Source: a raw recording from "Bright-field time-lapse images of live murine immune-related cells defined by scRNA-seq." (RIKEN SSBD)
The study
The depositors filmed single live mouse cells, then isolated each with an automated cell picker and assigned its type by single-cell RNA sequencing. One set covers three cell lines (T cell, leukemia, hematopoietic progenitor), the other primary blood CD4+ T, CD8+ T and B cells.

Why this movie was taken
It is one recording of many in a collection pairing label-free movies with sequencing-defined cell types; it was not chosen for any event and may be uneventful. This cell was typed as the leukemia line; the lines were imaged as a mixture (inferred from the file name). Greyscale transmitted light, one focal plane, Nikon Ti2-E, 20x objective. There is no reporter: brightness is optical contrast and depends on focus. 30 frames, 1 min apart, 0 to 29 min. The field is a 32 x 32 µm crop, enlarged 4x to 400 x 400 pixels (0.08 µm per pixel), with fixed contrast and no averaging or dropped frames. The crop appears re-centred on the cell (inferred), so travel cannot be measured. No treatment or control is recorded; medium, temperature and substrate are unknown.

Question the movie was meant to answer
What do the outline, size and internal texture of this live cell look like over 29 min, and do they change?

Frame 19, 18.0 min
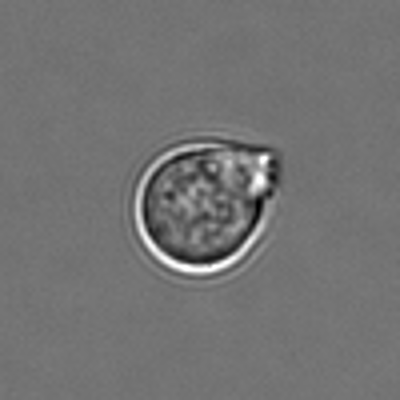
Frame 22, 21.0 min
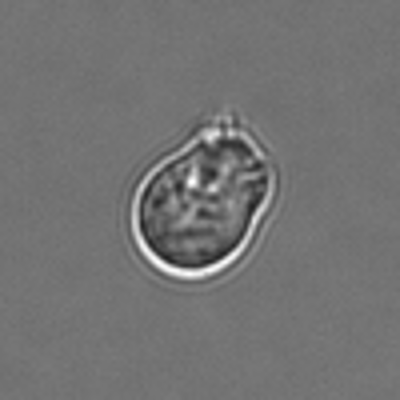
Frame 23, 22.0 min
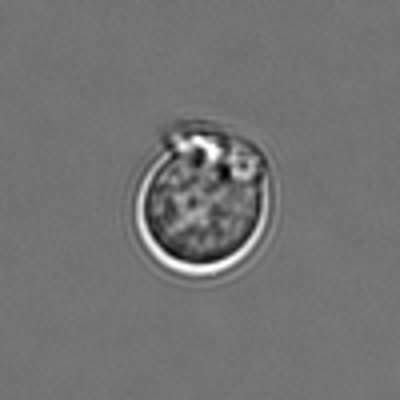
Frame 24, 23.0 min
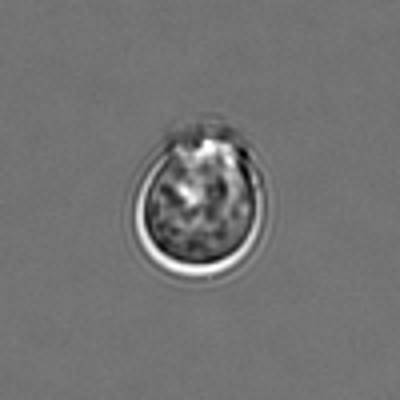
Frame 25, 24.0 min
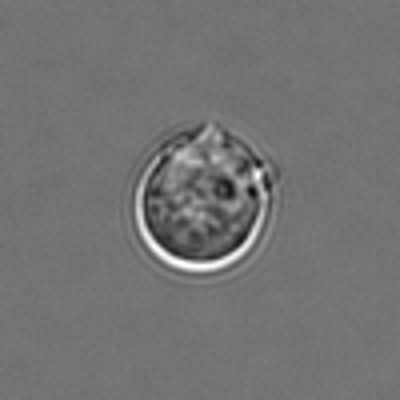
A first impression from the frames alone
A cap outside a persisting body edge becomes a content-filled lobe and collapses, all within about two minutes. Seen in frames: at 20 min the rounded body edge can still be traced beneath an irregular cap; at 21 min that edge is gone, granular contents fill a smooth-sided lobe and the cell has a waist; at 22 min the body is round with a folded cap. Established knowledge: in bleb expansion the old cortex can remain briefly at the base as a scar before it is dismantled. Inference: the lost edge could be such a barrier giving way and letting cytoplasm surge forward, an aborted amoeboid front. The cap's ruffled texture is unlike a simple clear bleb, so actin ruffling followed by contraction, or a tilt of an existing lobe into focus, could also explain it.

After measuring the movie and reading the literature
Ruffled cap, then a short-lived filled lobe
In one mouse leukemia cell, a round body with a frilly patch on one side became pear-shaped and round again within about two minutes, once in a 29-minute movie; the "wall" said to have given way is too faint to establish, and the cause was not tested.

The decisive tests (membrane, actin and myosin labels, 3D, 1-s frames, inhibitors) cannot be run here, and the one available test of a persisting edge did not pass at 20 min. The barrier-failure idea therefore stays untested.

What is seen is one event in one cell. This leukemia cell is a nearly round body, about 10 um across, that throws out frills and spikes at many positions. At 20 min a textured, ill-defined cap sits at the upper right; at 21 min the cell is pear-shaped with a smooth-sided lobe and a waist, frills remaining at the tip; at 22 min it is round with a folded cap. Area outside the fitted body circle goes 12.0, 26.7, 12.1 um2; the other frames reach 11.0 at most. Enlargement or cropping cannot make a 3.6 um lobe.

The edge said to persist and then vanish is weak. The normal rim measures 115-142 grey levels on clean arcs but 25-26 under the 20-min cap, within internal texture. The same test clearly recovers edges under frills in 3 of 5 control frames and marginally in 2. A thin line crosses the cap base, stronger than interior controls but 1.6-3.6 times weaker than in three control frames; it is not found at 21 min, and at about a raw pixel or two it could be optical. Rim-like steps on that arc were larger at 18, 19 and 22 min, perhaps from bright patches. None of the 5 control frames with an edge under a frill was followed by a comparable lobe. A bulge with bright contents already existed at 18-19 min.

Whether contents moved in is unproven. Estimated body radius dipped from 5.71 to 5.38 um and recovered while rough volume held, but similar or lower radii occur without such a lobe, and the cap was already as textured as the body. A lobe tilting into the single focal plane remains possible, although the opposite rim stayed in steady focus.

By eye, 1 of 5 other movies shows a similar sequence (plate12_77) and one more is suggestive; three do not in the frames viewed. I favour ordinary leukocyte protrusion and withdrawal, as inference.

The record mentions none of this. The nearest opened paper, PMC5614560, describes free-standing sheets and rosettes in HL-60 leukemia cells; actin scars at bleb bases are described in Dictyostelium; blebs grow in tens of seconds, so 1-min frames cannot order edge loss and entry. What remains new is a single unmarked example.

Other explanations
(a) Bleb growing from a ruffled site with loss of an old cortex at its base (about 15%; the specific barrier-failure version about 5%). For: faint line at the cap base at 20 min, none at 21 min; smooth lobe rim; smaller body radius with the lobe. Against: rim not above texture; line 1.6-3.6 times weaker than in three control frames; cap textured rather than clear; bulge came first; 0 of 5 control frames with an edge under a frill (5, 9, 12, 15, 16) was followed by a comparable lobe in the next frame (outside area 8.6, 5.3, 2.5, 1.6, 5.5 um2). Bleb growth takes tens of seconds (PMC9337749), so 1-min frames cannot order edge loss and entry.
(b) An existing or tilted lobe turned into the focal plane (about 20%). For: one plane; caps change place and focus each minute; bulge present at 18-19 min. Against: steady opposite halo and smaller body radius at 21 min; both modest.
(c) The faint line is the far body edge, or nucleus or cell body seen through an overlying sheet; this can hold with any mechanism above. For: edges under frills in other frames without a surge; plate11_57 shows a round inner body inside veils. Nothing decisive against.
(d) Splice or display artefact causing the lobe (under 5%): no duplicate frame, steady halo.

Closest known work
NEAREST: PMC5614560 (opened): neutrophil-like HL-60 leukemia cells make free-standing lamellar sheets and rosettes that look amorphous in conventional light microscopy. Same: frilly leukemia-cell protrusions. Differs: 3D, markers, crawling on fibronectin or in collagen; the passages read do not describe a filled lobe following a cap. Left as new: one unmarked example of a cap-to-lobe-to-round sequence in a mouse leukemia line; no new mechanism.
PMC9037949 (opened): Dictyostelium blebs leave an old cortex (actin scar) that disintegrates, with myosin accumulation and cortex gaps. Same: the mechanism proposed. Differs: organism, agarose compression, markers, about 1.7 s frames.
PMC9337749 (opened): review; blebs grow in tens of seconds by cytoplasmic flow, conserve volume, retract by a reformed cortex. Not this cell.
PMC3989058 (opened): review of bleb initiation, growth, retraction.
PMC5010735 (opened): zebrafish progenitors make actin-rich protrusions and blebs in different migration phases; not a cap turning into a lobe.
PMC4749172 (opened): blebbing and lamellipodial Walker carcinosarcoma sublines; no such sequence in passages read.
PMC12699424 (opened, abstract only): old cortex degraded as a new one forms.
PMC5800805 (opened): no match for scar terms.
PMC3212573, PMC7725310 (not opened): pseudopod cycles, including in suspension.

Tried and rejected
Edge contrast at the fixed body radius: negative under the frame-21 cap at 20-70 degrees, but an edge could lie at another radius, so replaced by path tracing with interior nulls and control frames. Four line/edge profiles: only the two line profiles stand out at frame 21. Body-radius fall as proof of flow: rejected, similar or lower radii occur elsewhere (frames 1, 24, 27) and the fit varies with the arc. Lobe texture as proof of content entry: rejected, the cap was as textured. Whole-mask area (137/140/137 um2): uninformative, the lobe adds little. Other movies compared only by eye, partly on odd frames; no quantitative edge or lobe test run on them.

